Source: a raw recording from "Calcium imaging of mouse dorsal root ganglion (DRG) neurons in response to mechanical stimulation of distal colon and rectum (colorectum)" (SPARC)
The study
The colorectum, spinal nerves and T12 to S1 DRGs are removed together and kept in warm Krebs solution. The authors apply distension, mucosal shear and chemical stimuli to the colorectum and image the attached ganglia, to characterise colorectal sensory neurons and where they lie.

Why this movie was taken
It is one of many routine recordings across mice, ganglia and stimuli, not chosen for its content. It shows the S1 DRG of a female mouse (16.7 weeks, saline group); the stimulus, read from the file name, is fluid flow along the colorectal lining. VGLUT2 neurons express GCaMP6f (brighter when calcium rises); only a small share of a ganglion's neurons serve the colon. Widefield. Top: fluorescence, reduced in size. Bottom: the same field aligned, each spot's rise over its baseline relative to its surroundings (black none, white 4%), lightly smoothed; it hides field-wide changes, and focus shifts, movement or debris can light it up. Rings or crescents there when tissue shifts are probably dust. 175 frames, one kept in 12 of 2100, over about 35 s (timing inferred from this mouse's other recordings), so brief events can be missed. Stimulus onset and scale are not recorded.

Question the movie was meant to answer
Do any neurons in this ganglion change their calcium signal during mucosal shear of the colorectum, and if so, where and when?

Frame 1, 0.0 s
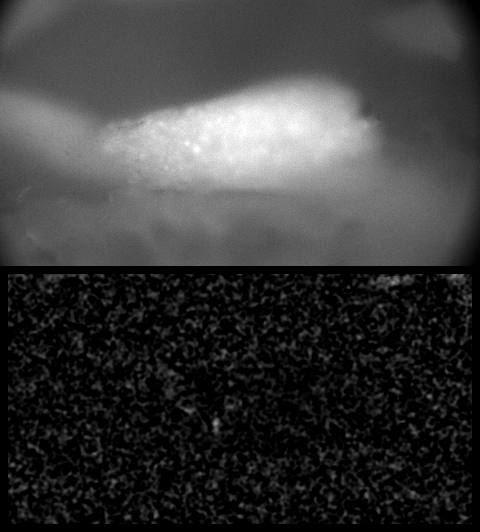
The S1 ganglion houses the cell bodies of sensory neurons whose axons divide, one branch running out through the spinal nerve toward the periphery and the other toward the spinal cord. Only a few of these neurons innervate the colorectum. When flow shears the mucosa, sensitive endings there should depolarise, directly or perhaps through signals from the epithelium, and fire. Spikes that invade the soma open voltage-gated calcium channels, and GCaMP6f reports the calcium entry as a fast rise with a slower decay. The experiment asks which somata, if any, are recruited this way.

At the start the ganglion looks largely quiet. VGLUT2 neurons glow densely through its swollen body, resolved as packed round somata toward one tapered end and blurred by out-of-focus light elsewhere, while a dimmer nerve or root joins that end. Two somata stand out as bright, but steady brightness may reflect high GCaMP expression or resting calcium rather than firing. The change map is mostly noise, with one faint, soma-scale spot near those cells. It could be a neuron slightly above its baseline, perhaps from spontaneous activity, or a small focus shift; one frame cannot decide. Stimulus onset is unknown, so this is not necessarily an unstimulated state.

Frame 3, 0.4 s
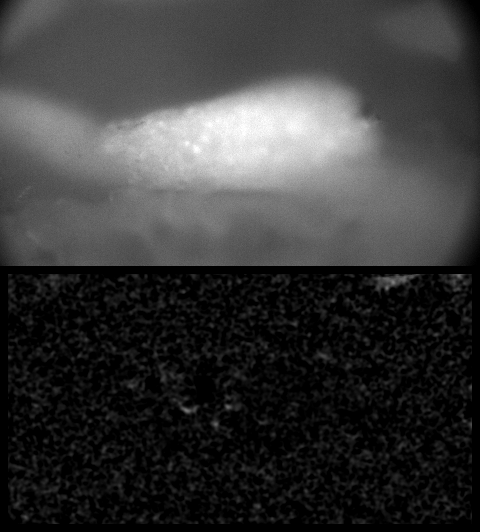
No neuron is newly recruited over these 0.4 s, but one may be coming down from a brief rise. The soma-scale spot beside the two bright neurons, on the side toward the swollen body, loses roughly half its signal while staying in place. A falling GCaMP6f signal of this size would fit calcium being cleared after a few spikes. The ganglion itself is still, and other somata keep the same contrast, so neither a tissue shift nor a focus change explains the fall well; noise in the first frame leaves some doubt.

The small crescent and faint patch nearby form part of two ring outlines, probably dust on the optics, so they say nothing about firing. The two bright somata stay bright without a rise, which favours high indicator expression or resting calcium over a fresh burst. The rest of the ganglion shows no local response, and the signal at the field's edge lies outside it.

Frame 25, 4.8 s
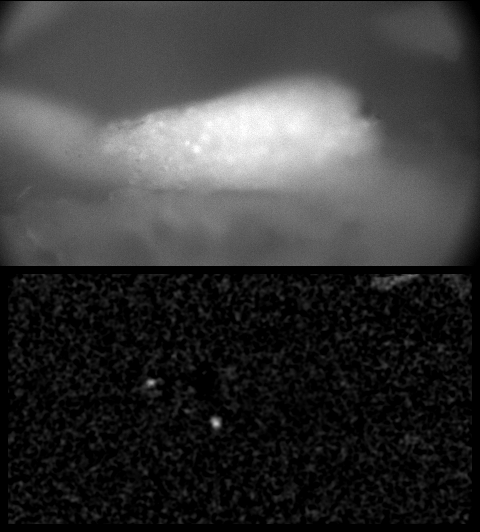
One neuron is probably firing intermittently at rest, and a second begins to respond as the ganglion is first pulled. The soma beside the bright pair waxes and wanes about once a second, with high points near 1.0, 2.0, 3.2 and 4.2 s and low points between, before strengthening at 4.8 s. The ganglion stays still until about 4.4 s and other somata hold their contrast, so these fluctuations fit short bursts of spikes followed by calcium clearance, probably ongoing activity rather than a response.

From about 4.6 s a second soma rises near the tapered end, close to the ganglion's upper margin. At the same moment the ganglion is displaced slightly, and the crescents fade because the tissue has moved relative to dust. Visible somata do not sharpen with this shift, so refocusing is a poor explanation for the new signal. A mechanical stimulus to the colorectum could both tug the attached ganglion and excite this cell, but the stimulus time is unrecorded.

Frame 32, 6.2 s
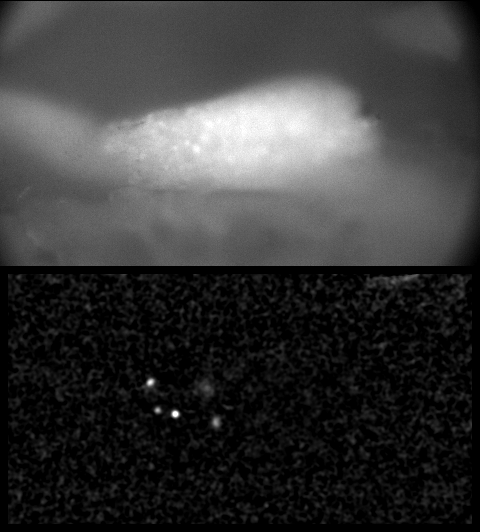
Three neurons toward the tapered end now hold raised calcium, strong evidence of local firing. The cell near the upper margin keeps brightening. Two more soma-sized signals appear by 5.0 s: the strongest reaches the top of the scale by about 5.2 s and stays there, while its smaller neighbour holds at a lower level. Fast rises followed by a second of plateau suggest repeated spikes keeping calcium entry ahead of clearance. The two new cells rise a few tenths of a second after the ganglion is displaced, while neighbouring somata keep their contrast to within about 1%, so a focus change cannot account for rises of several percent. Near-simultaneous onsets suggest a shared mechanical drive.

The neuron beside the bright pair dims by 5.6 s and partly recovers, continuing its own irregular course. Nearby, a diffuse patch grows while the tissue is held still, so it is probably a responding neuron lying out of focus; a compact soma responds at this place in a distension recording of the same ganglion at another depth. Most of the ganglion shows no local rise.

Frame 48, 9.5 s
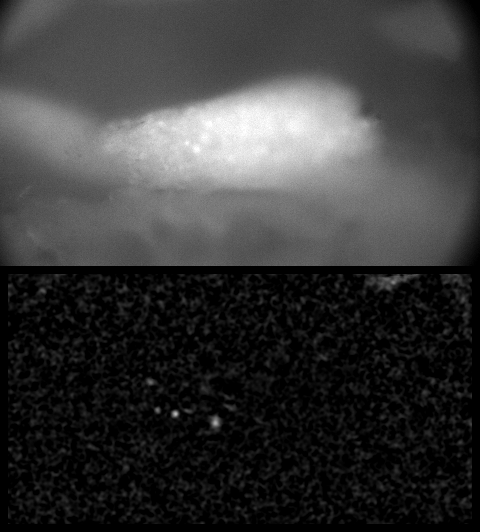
The three active neurons toward the tapered end are coming down from their calcium peak, each on its own course, while the ganglion is still held in its displaced position. The strongest stays at the top of the scale until about 8.4 s, then dims over the next half second; clipping at 4% could hide an earlier decline. The cell near the upper margin drops by 6.8 s, recovers at 7.2 and 8.9 s, and is faint at 9.5 s, while their small neighbour loses roughly 40%. Falls that begin before the tissue moves back favour slowing spikes, probably adaptation of the endings to a held stimulus, with pumps and mitochondria clearing the calcium.

The neuron beside the bright pair follows a different rhythm, dim near 7 s and 9 s and bright near 8.2 and 9.5 s, and this too occurs while the tissue is steady, so intermittent firing is likelier than movement. At about 9.4 s the ganglion recoils, which brings the crescents back; the diffuse patch, probably an out-of-focus neuron, fades with it.

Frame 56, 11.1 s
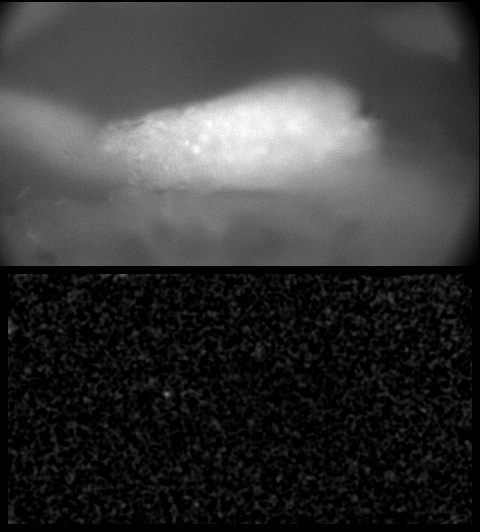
The three tapered-end neurons lose their calcium signals as the ganglion rests back in its original position, probably because the drive that was displacing it has ended. The recoil was over by about 9.5 s, yet the strongest cell and its small neighbour fade until about 10.2 s and the cell near the upper margin lingers until about 10.7 s. A focus change would act as fast as the movement itself and blur other somata too, and neither happens. Fades lasting about a second, each at its own pace, fit spikes stopping and calcium being cleared. The neuron beside the bright pair also falls quiet after about 10 s.

A faint spot grows from about 10.5 s between the positions of the upper and strongest cells and persists at 11.1 s. It begins while the tissue is still, so it is probably a fourth neuron starting to fire. At about 11.0 s the ganglion is pulled again, and the crescents vanish as the tissue moves off the dust. None of the three has clearly risen again yet.

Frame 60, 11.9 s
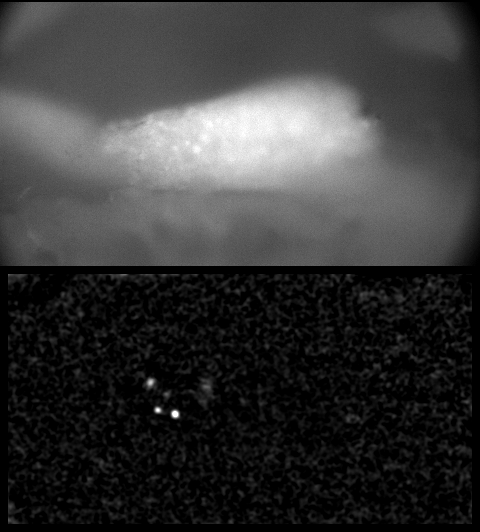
The same three tapered-end neurons are recruited a second time, just after the ganglion is pulled again and farther than before. All three are visible by 11.3 s, within about 0.3 s of the shift. The strongest reaches the top of the scale by 11.5 s, while its small neighbour and the upper cell climb more gradually. Surrounding somata change contrast by no more than about 1%, so refocusing does not explain rises of 4 to 9%. The diffuse patch near the bright pair returns more slowly, as an out-of-focus responding neuron would.

The first pull lasted about 4.6 s and the second begins about 6.4 s after it, larger in size. Published recordings from this preparation use distension steps of 5 s at rising pressure (PMC6513768), and this mouse's distension recordings displace the ganglion in the same pattern and recruit the same somata. The stimulus here may therefore be graded distension rather than the mucosal shear read from the file name.

The fourth cell, between the upper and strongest, peaks near 11.3 s and then weakens as the others hold, as a brief burst at stimulus onset would.

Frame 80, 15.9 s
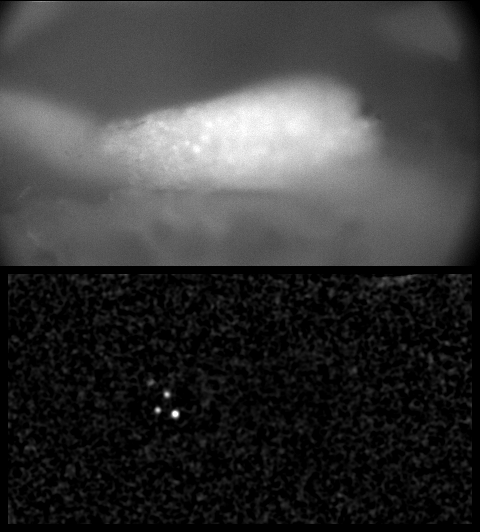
A fourth neuron is probably firing in intermittent bursts while its neighbours hold a sustained response. It lies between the upper and strongest cells, exactly where the 10.9 s candidate appeared. It is nearly silent at 12.5 and 13.3 s, distinct at 13.9 s, weak at 14.5 s, strong at 15.3 s and dimmer by 15.9 s. GCaMP6f can follow brief spike bursts this quickly, and these swings come while the ganglion is held displaced and other somata keep their contrast.

The strongest neuron shows its own course: it stays at the top of the scale until about 14 s, sags to little more than half by 15.1 s, just as the fourth cell climbs, then recovers fully by 15.9 s. Opposite changes in close neighbours point to separate spike trains rather than focus. The small neighbour holds until about 15.3 s and then dims, and the upper cell, steady until then, falls by about half. The diffuse patch fades gradually over the whole interval, perhaps through adaptation. The ganglion starts to recoil only at about 15.8 s, after these declines begin.

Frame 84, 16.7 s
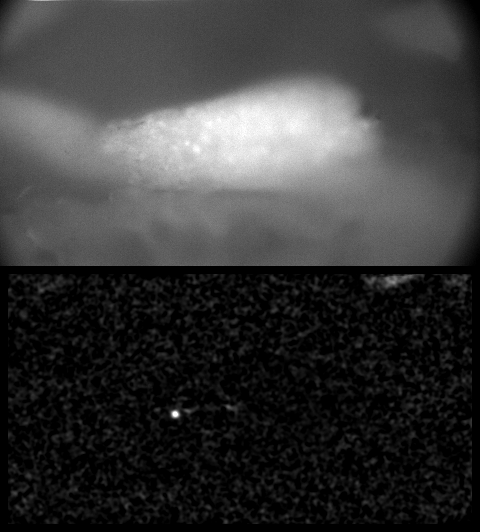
Only the strongest of the four neurons still holds a clear calcium signal as the ganglion recoils. The upper cell, the intermittent fourth cell and the small neighbour fade through 16.1 s and are nearly lost by 16.7 s. Their declines began shortly before the recoil and run on for about half a second after most of it, so they fit spikes stopping and calcium being cleared once the stimulus is withdrawn. The returning streaks and crescents near the bright pair, and the patch at the field's edge outside the ganglion, only mark the tissue coming back to its resting position relative to dust and the field border.

The strongest neuron stays at the top of the scale throughout, whereas it disappeared with its neighbours around 10–11 s. Its persistence suggests continued spiking that outlasts the stimulus, although clipping could hide a partial decline. Other somata in the same region keep their contrast, so focus does not separate it from its neighbours. The same cell answered the first pull weakly enough to fall silent between pulls, so stronger drive may have prolonged its firing.

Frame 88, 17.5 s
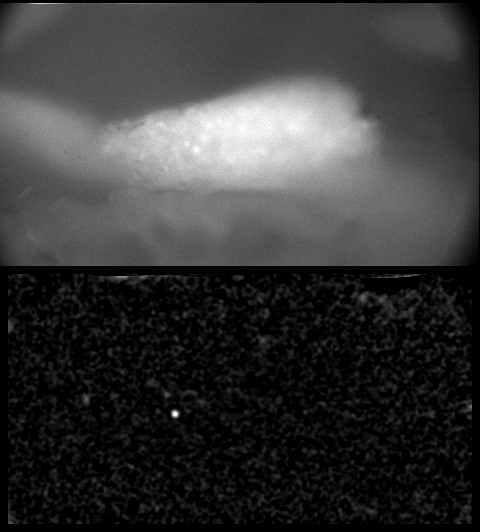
The strongest neuron keeps its raised calcium through the whole rest between two pulls of the ganglion. The streaks beside the bright pair persist until 17.1 s and are gone by 17.5 s, and the edge signal outside the ganglion changes shape, because the tissue is displaced a third time at about 17.4 s. This soma stays compact and at or near the top of the scale, with only a slight sag by 17.5 s. Continued spiking, with calcium entry balancing clearance, is the simplest explanation, because the neighbouring responders cleared their calcium within a second of the same recoil. Slow clearance after an earlier burst is less likely, but clipping hides any gradual decline.

The small neighbour has not clearly returned, and only faint specks appear at the upper and fourth cells' positions at 17.5 s. They may be the first calcium entry of a new response, but they are barely above the noise. The rest of the ganglion shows no convincing local rise.

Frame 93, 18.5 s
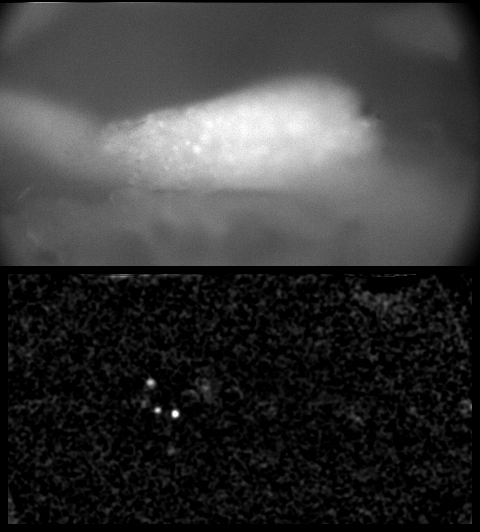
The upper cell and the small neighbour are recruited a third time, following the new pull of the ganglion at about 17.4 s. The upper cell is visible by 17.7 s and nearly plateaus by 17.9 s, while the small neighbour climbs until about 18.3 s and holds. These rises take several tenths of a second after the shift is complete, and other somata keep their contrast, so calcium entry explains them better than refocusing. The strongest neuron returns fully to the top of the scale after a slight sag, probably with its firing renewed, though clipping hides the detail.

The fourth cell comes up first, peaks at 17.7–17.9 s and fades by 18.3 s as the others rise, the same order as around 11 s. A burst at stimulus onset followed by rapid adaptation would give this phasic course, in contrast to the sustained firing of its neighbours. The diffuse patch near the bright pair returns by 18.3 s, probably an out-of-focus neuron joining in. Faint spots toward the nerve side and below the strongest cell are too weak to call.

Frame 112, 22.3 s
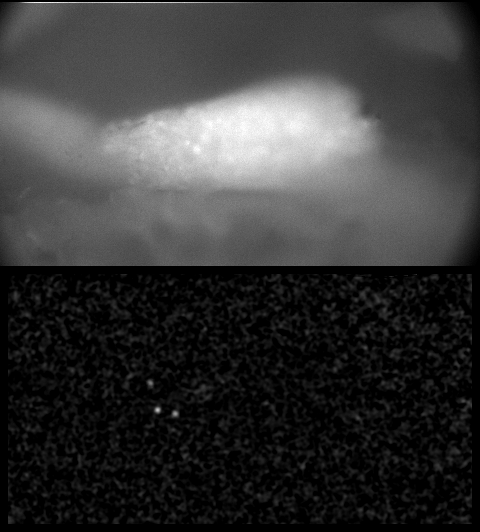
The strongest neuron finally loses much of its signal, probably because its firing slows near the end of this pull. It stays near the top of the scale until 21.7 s, then drops to a modest level by 22.3 s. Its fall begins at about 21.9 s, while the ganglion is still held displaced; the recoil only starts around 22.3 s. Its small neighbour, which had been sagging, recovers slightly over the same moments. This reverses 16.5 s, when the small cell was fading and the strongest persisted, so the two cells run separate calcium courses.

The upper cell wavers around a plateau until about 21.3 s, then declines first and is faint at the end. A fall within 0.6 s from a clipped peak is quick for a DRG soma, but only a few percent of fluorescence has to be lost. The edge signal outside the ganglion disappears by 22.3 s, marking the start of the recoil rather than any neural event. A weak, blurred spot below the strongest cell comes and goes too faintly to call.

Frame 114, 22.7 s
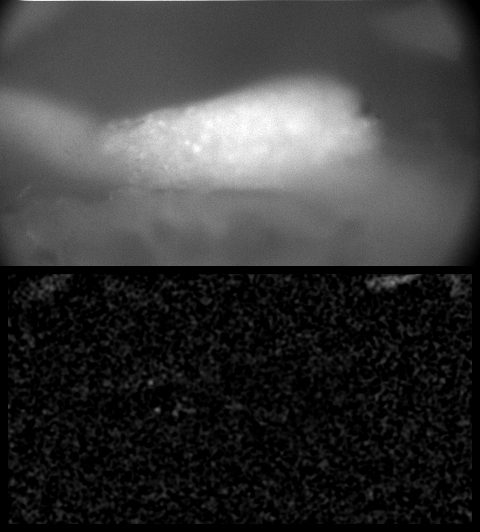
The three responding neurons lose most of their remaining signal together as the ganglion recoils, probably because a shared drive is ending. Compact signals stand out at the upper cell, the small neighbour and the strongest cell at 22.3 s. The small neighbour falls fastest, by about half, while the upper cell, already low, fades only slightly by 22.7 s. Unequal falls within one movement, with other somata keeping their contrast, fit spikes stopping and calcium being cleared better than blurring.

The movement itself is plain: patches outside the ganglion reappear at 22.5 s and grow, and streaks appear next to the strongest cell. Those streaks are the dust outline beside it becoming visible again as the tissue returns to its resting position, not that soma's signal breaking up. The recoil and the calcium falls need not be cause and effect; withdrawing a stimulus from the colorectum would release the ganglion and silence the afferents at once. No new neuron appears.

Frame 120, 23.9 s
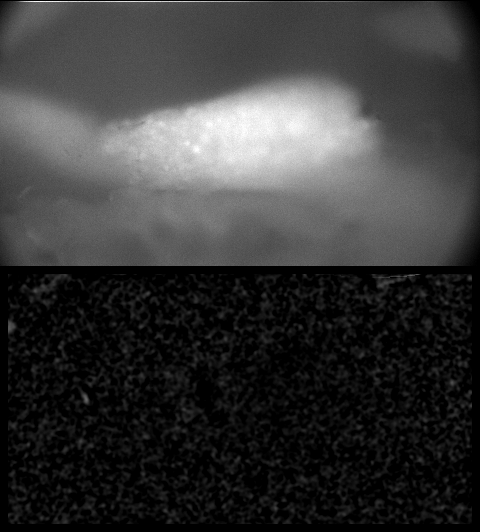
The responding neurons clear their last calcium and fall silent, including the strongest, which had kept its signal through the rest at 16–17 s. The faint remaining signals sink gradually into the noise, the upper cell's last, by about 23.7 s, while the ganglion lies still in its resting position. A slow fade without movement is what calcium clearance after firing should look like, and other somata stay as visible as before, so these cells are unlikely to be hidden by focus.

Streaks flanking the bright pair hold from 22.9 to 23.7 s, then vanish at 23.9 s, just as the patches outside the ganglion collapse and a thin streak appears where the nerve meets the tapered end. So many unrelated places changing within 0.2 s means the ganglion is being pulled again. The nerve-side streak is elongated and appears with the pull, so it is probably a displaced edge or debris rather than a firing soma. No neuron is recruited yet.

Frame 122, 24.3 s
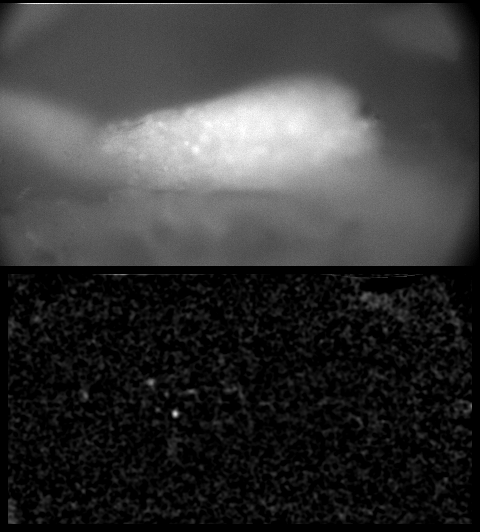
Two responding neurons rise again together as the ganglion is pulled a fourth time, a fresh recruitment rather than refocusing. The brighter is the strongest cell, on the tapered-end side of the bright pair. It is only a faint speck at 24.1 s and stands out sharply by 24.3 s, a rise fast enough for GCaMP6f after a short burst of spikes. The second, weaker one is the upper cell near the ganglion's margin, which climbs over the same 0.2 s. A faint signal also appears at the fourth cell, and the small neighbour has not yet clearly joined.

The displacement is nearly complete by 24.1 s, before most of these rises, and other somata keep their contrast across it. The short streak near the cells, the fading streak on the nerve side and the patches outside the ganglion mark the movement itself. Shared drive from the colorectum therefore remains the best explanation for the paired onset, with the tissue tugged by the same stimulus.

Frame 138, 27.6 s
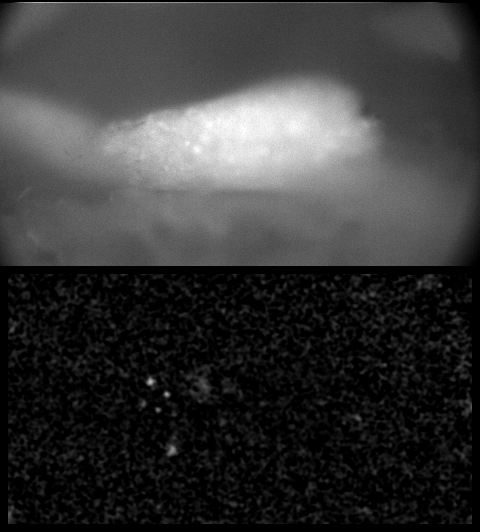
Calcium falls in the strongest tapered-end neuron and its small neighbour while the ganglion is still held displaced, the clearest sign of adaptation so far. The strongest cell is near the top of the scale by 24.7 s, while its neighbour and the upper cell brighten more slowly. The strongest dims from about 25.7 s and is nearly lost by 27.6 s, and its neighbour follows later. The upper cell and the diffuse patch largely hold over the same two seconds. A gradual, selective loss under a maintained pull fits endings that adapt, spikes that slow and calcium being cleared, and other somata keep their contrast.

Two further cells contribute. A soma on the nerve side of the small neighbour appears weakly from about 24.5 s and stays at a low level. The fourth cell flickers, with a brief rise at 25.1–25.5 s and a stronger one at 27.4–27.6 s, as short bursts would give. The blurred signal below the cluster may be a neuron out of focus or displaced tissue. The neuron beside the bright pair is seen only faintly and briefly near 24.7 s.

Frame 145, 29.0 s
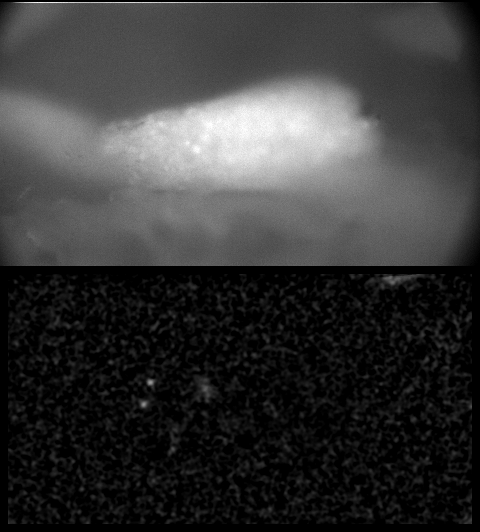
Neighbouring neurons at the tapered end now change in opposite directions while the ganglion is held displaced, which fits individual firing patterns. Of the small cluster visible at 27.6 s, the upper cell keeps most of its signal, as a slowly adapting afferent would. The soma on the nerve side climbs steadily, distinct by 28.0 s and strongest at 29.0 s, well before the tissue moves again, so renewed spiking is likely. The small neighbour and the fourth cell fade and are lost by about 28.8 s, at a pace suited to calcium clearance. The strongest cell makes a brief, small comeback at 28.0 s and is also gone by 28.8 s.

Other somata do not sharpen or blur in opposite directions over this second, so a tilt through focus is a weak rival. The blurred signal below the cluster thins into a faint streak, leaving its identity open, and the diffuse patch persists. The field's edge outside the ganglion lights up by 29.0 s as the next recoil begins. The swollen body still shows no local response.

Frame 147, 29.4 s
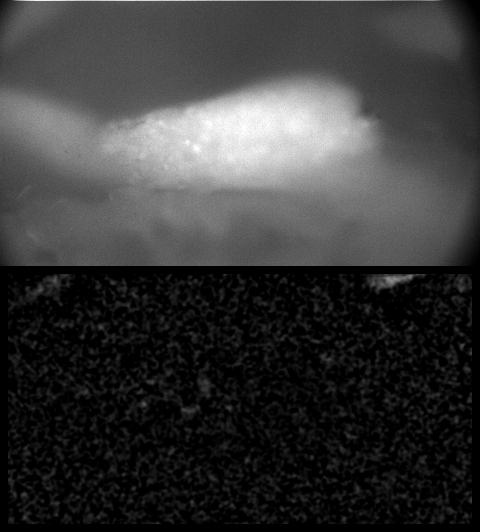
The last two responding neurons decline as the ganglion recoils, at different rates, probably because the drive has ended. The upper cell falls by more than half within 0.4 s and is close to the noise at 29.4 s. The soma on the nerve side falls more slowly, still compact at 29.2 s and holding roughly half its signal, though faint, at 29.4 s. Different rates in two cells within one movement suggest separate calcium clearance or a brief after-discharge in the second, and other somata keep their contrast through the recoil.

The short crescent that appears beside the bright pair, and the signals outside the ganglion that spread to a second corner of the field, show the tissue returning to its resting position. The diffuse patch shrinks with them, as an out-of-focus neuron losing its drive would, although a small change in focus cannot be excluded for so blurred a source. No new neuron is recruited.

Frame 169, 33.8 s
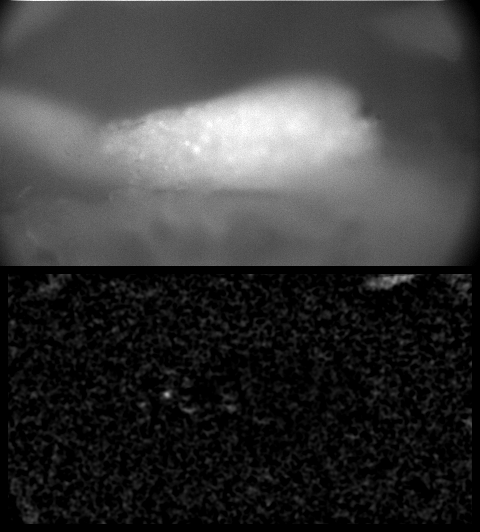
One neuron raises its calcium on its own while the ganglion lies still, one of the clearest signs of individual firing in the recording. After the recoil at 29.4 s the nerve-side soma fades out by about 30.5 s, and the cluster is then essentially silent for two seconds. A single round soma switches on between 32.4 and 33.0 s and is still clear at 33.8 s. It is the intermittent fourth cell, lying between the upper cell's position and the strongest cell's, not the strongest cell itself, which stays dark throughout. A burst of spikes opening somatic calcium channels would do this, with further spiking or slow clearance sustaining the signal.

Movement does not explain it. The ganglion holds its resting position from about 30 s, and the crescents beside the bright pair look much the same before and during the rise. A very faint return of the nerve-side soma near 33.6 s is only a possibility. With no pull on the tissue at this moment, the activity is probably spontaneous or delayed, rather than a direct response.

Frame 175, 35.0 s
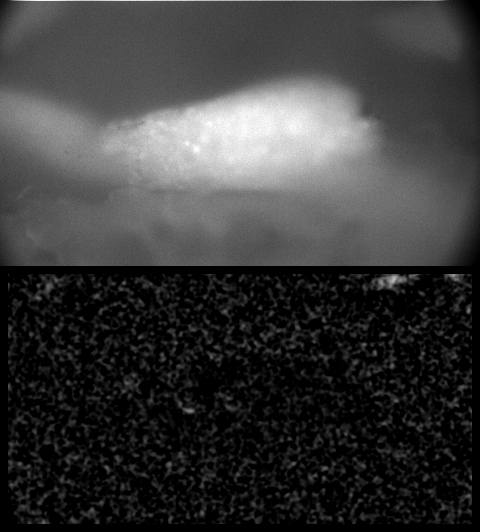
The lone active neuron, the intermittent fourth cell, stops firing and clears its calcium. Its soma is clearly weaker at 34.0 s, close to the noise at 34.2 s, and does not clearly return. The ganglion stays still, and the crescents and the patches outside it barely change, so movement does not explain the fall, as it did not explain the onset. A drop within about 0.4 s is quick for a DRG soma, but a small rise needs little clearance to disappear. A faint signal on the nerve side lingers until about 34.6 s and fades. The noisier last frame is not neuronal activity.

The recording ends with no soma clearly active. Over its course, three neurons at the tapered end raised calcium during four successive pulls on the ganglion and cleared it afterwards, except that the strongest bridged one rest, while a fourth fired in its own intermittent pattern. The swollen body gave no convincing response. The four-step pattern resembles this mouse's distension recordings more than its shear recordings, so these cells are probably colorectal mechanosensory afferents, but shear may not be what drove them.

